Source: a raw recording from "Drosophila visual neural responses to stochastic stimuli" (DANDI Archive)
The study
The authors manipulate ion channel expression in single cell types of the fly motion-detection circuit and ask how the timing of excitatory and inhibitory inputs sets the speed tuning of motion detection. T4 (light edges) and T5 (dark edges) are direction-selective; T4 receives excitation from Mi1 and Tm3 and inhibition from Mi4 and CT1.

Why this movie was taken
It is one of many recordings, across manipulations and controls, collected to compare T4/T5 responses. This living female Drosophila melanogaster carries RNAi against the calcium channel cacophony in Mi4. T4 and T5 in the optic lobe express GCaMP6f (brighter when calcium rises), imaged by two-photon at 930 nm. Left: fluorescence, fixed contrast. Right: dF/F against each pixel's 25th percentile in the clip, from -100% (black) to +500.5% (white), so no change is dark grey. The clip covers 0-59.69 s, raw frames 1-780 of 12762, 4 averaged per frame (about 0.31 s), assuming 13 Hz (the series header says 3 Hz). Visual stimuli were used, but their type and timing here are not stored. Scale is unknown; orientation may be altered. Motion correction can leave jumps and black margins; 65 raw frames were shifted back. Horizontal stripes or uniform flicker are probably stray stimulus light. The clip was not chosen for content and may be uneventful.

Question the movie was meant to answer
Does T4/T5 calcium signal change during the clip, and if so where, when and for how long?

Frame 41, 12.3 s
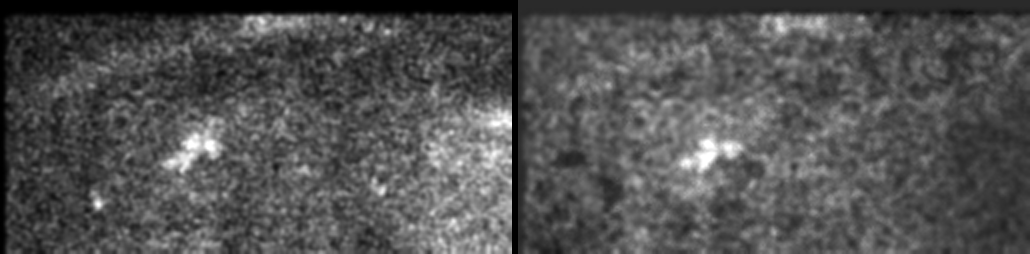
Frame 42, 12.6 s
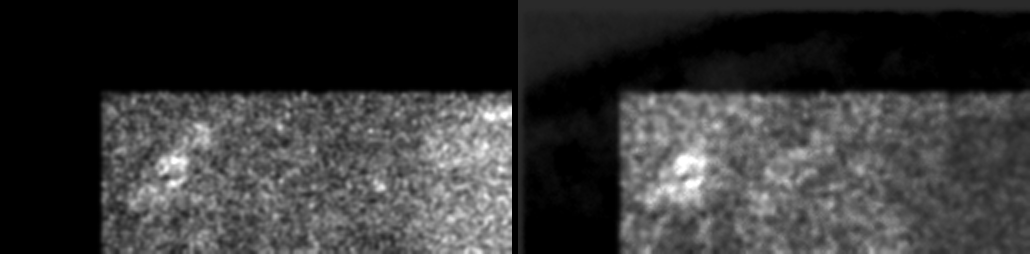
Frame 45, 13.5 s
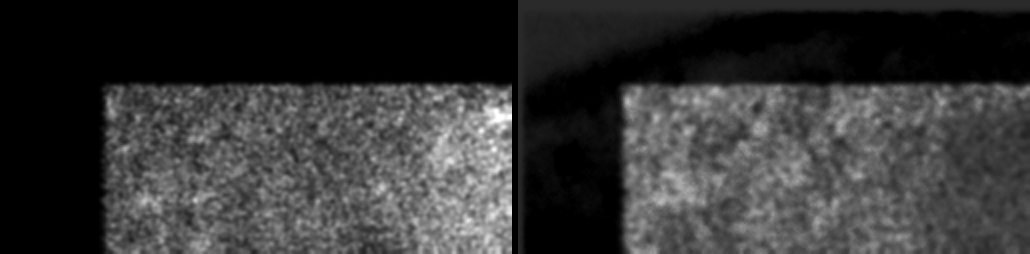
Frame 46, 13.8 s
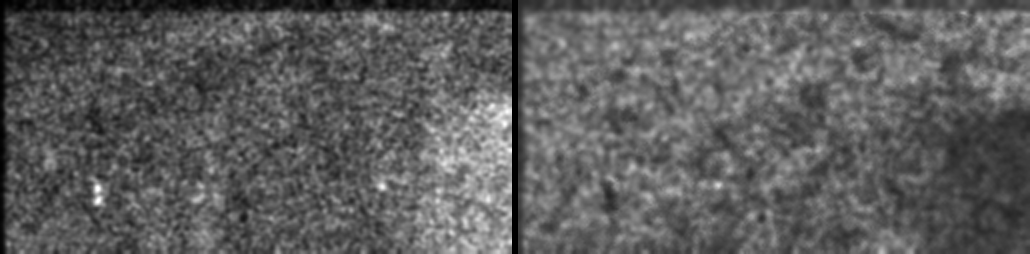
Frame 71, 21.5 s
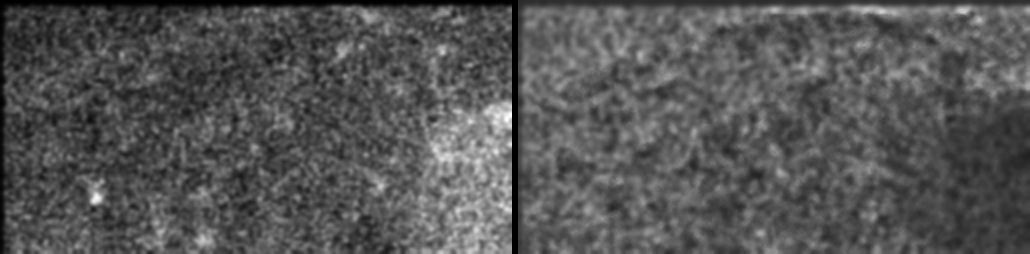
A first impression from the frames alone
T4/T5 activity travels inward in two bouts and outward in the next two, on neighbouring strips. Seen: active patches step toward the compact spot at 11-13 s and 23-25 s. They step from near the compact spot toward the standing region at 34-36 s, and again outward at 46-48 s (frames 151-157), on a strip mostly slightly deeper. Known: T4/T5 cells of each preferred direction end in their own lobula plate layer. Inference: these may be two layers carrying opposite motion across a shared retinotopic map, visible without averaging trials.

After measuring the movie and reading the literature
Opposite motion lights up neighbouring strips, as expected
As bright and dark edges probably swept the fly's view, a patch of nerve-ending activity ran one way along one strip of the visual brain for the first two sweeps and the other way along a mostly separate, parallel strip for the next two, which fits known neighbouring layers tuned to opposite motion.

What could not be tested comes first: the file has no stimulus log, scale or layer label, and each sweep occurs once. The layer reading is therefore inference.

T4 and T5 cells report local motion and send axons to four lobula plate layers, one per direction, with adjacent layers opposed (32, 35). The first reader saw patches run inward twice, then outward twice on a nearby strip, and guessed at two such layers.

The observation holds in 4 of 4 bouts. The patch moves inward in bouts 1 and 2 and outward in bouts 3 and 4 (36). Strip B lies about 27-49 display pixels deeper where the strips can be compared (21), while static landmarks differ by at most 5-6 pixels between bouts 2 and 4 (36). Bouts within a pair share 0.35 and 0.20 of the smaller active mask; across pairs the shares are 0.17, 0.03, 0 and 0. Dropping frames with black margins widens this to 0.51 and 0.43 against at most 0.12 (36). The detector found no blobs in 83 quiet frames (36).

Some measurements go against a clean split. At a stricter threshold the main movie's same-pair overlaps (0.12, 0.08) barely exceed bout 1-3 (0.08), and without registration bout 1-3 equals 3-4. The inner end of strip A also fires early in bout 3 (21, 36).

The reader missed the background light, which rises, falls, rises and falls once per bout (7); four similar ramps appear in 6 of 6 movies (37). This suggests bright, dark, bright and dark edges (inference). Each strip is active with one rise and one fall, so the strips differ by direction rather than polarity.

Two of five other movies repeat the pattern, both Mi4 cac RNAi, although one sweep in each is weak. The one mappable control does not separate strips; the tetanus-toxin fly lacks falling-light responses; the fifth movie is too shifted (36, 37). The claim covers these three RNAi flies only.

Averaging four raw frames limits timing to 0.31 s and can ghost frames that mix shifted and unshifted images, but it cannot create ordered travel; dropping those frames strengthened the result. The excerpt gives one pass per condition. Depth movement remains the main technical rival.

I put opposed, retinotopic direction groups, probably adjacent layers, at about 80%. Henning et al. imaged the same indicator in the same terminals with moving ON and OFF edges and describe layers, opposition and retinotopy (32). The source paper could not be opened (8). The movie is an illustration of known biology, not a discovery.

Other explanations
1. In-plane movement or registration makes two strips of one (about 4%). Against: landmarks differ by at most 5-6 px between bouts 2 and 4 while the offset is 32-49 px; dropping margin frames strengthens the separation (36). For: without registration, bout 1-3 overlap equals 3-4.
2. Movement in depth samples another part of one layer (about 7%). For: the tissue jumps during bouts 1 and 3 and one plane cannot exclude it. Against: landmark pattern correlations stay 0.79-0.98 in all four bouts, and two other flies show the same logic.
3. Spontaneous or arousal wave (about 2%). Against: bouts coincide with light ramps whose timing is similar in six movies (37).
4. Stray light itself moving (under 1%). Against: light raises the whole field; the patches are compact and local.
5. Strips are T4 versus T5, not direction groups (about 3%). Against: each strip is active with one rising and one falling ramp.
6. Strips reflect direction-tuned groups that are not adjacent layers, or partial tuning (about 4%). For: the strip-A inner end in bout 3, and control overlap.

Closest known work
Nearest: PMC8769539 (Henning 2022; passages read): GCaMP6f in T4/T5 lobula plate terminals, ON and OFF edges in eight directions, four layers, adjacent layers with opposite tuning, retinotopic. Same: indicator, cells, edge stimuli (inferred here), layer and retinotopy logic. Differs: population maps with known stimuli, 14 flies. What is left as new: only that the pattern is visible in single passes in three Mi4 cac RNAi flies.
PMC7069908 (review; passages read, 35): adjacent layers represent opposite directions.
PMC5047565 (passages read, 23): T4/T5 terminals, sublayers for four cardinal directions; gratings, maps rather than travelling patches.
PMC12488493 (passages read, 33): T4 types, layers, retinotopy from connectome and H2 recordings; not population imaging.
PMC5582866 (abstract only, 29, 34): T4 and T5 each have four direction subtypes.

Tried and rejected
Curve distance for the outer end of strip B: extrapolated beyond strip A's data. All-blob rank correlation for bout 2: misleading because the first site stays lit, but reported. Pixel maps of other5: too much black. Control other6 as a replicate: rejected after the direction and overlap tests (36). Absence of falling-light responses in other4 as a Mi4 TNT effect: one fly, different plane. Draft errors corrected: quiet frames 83, not 108; repeats reduced from 3 to 2 of 5.

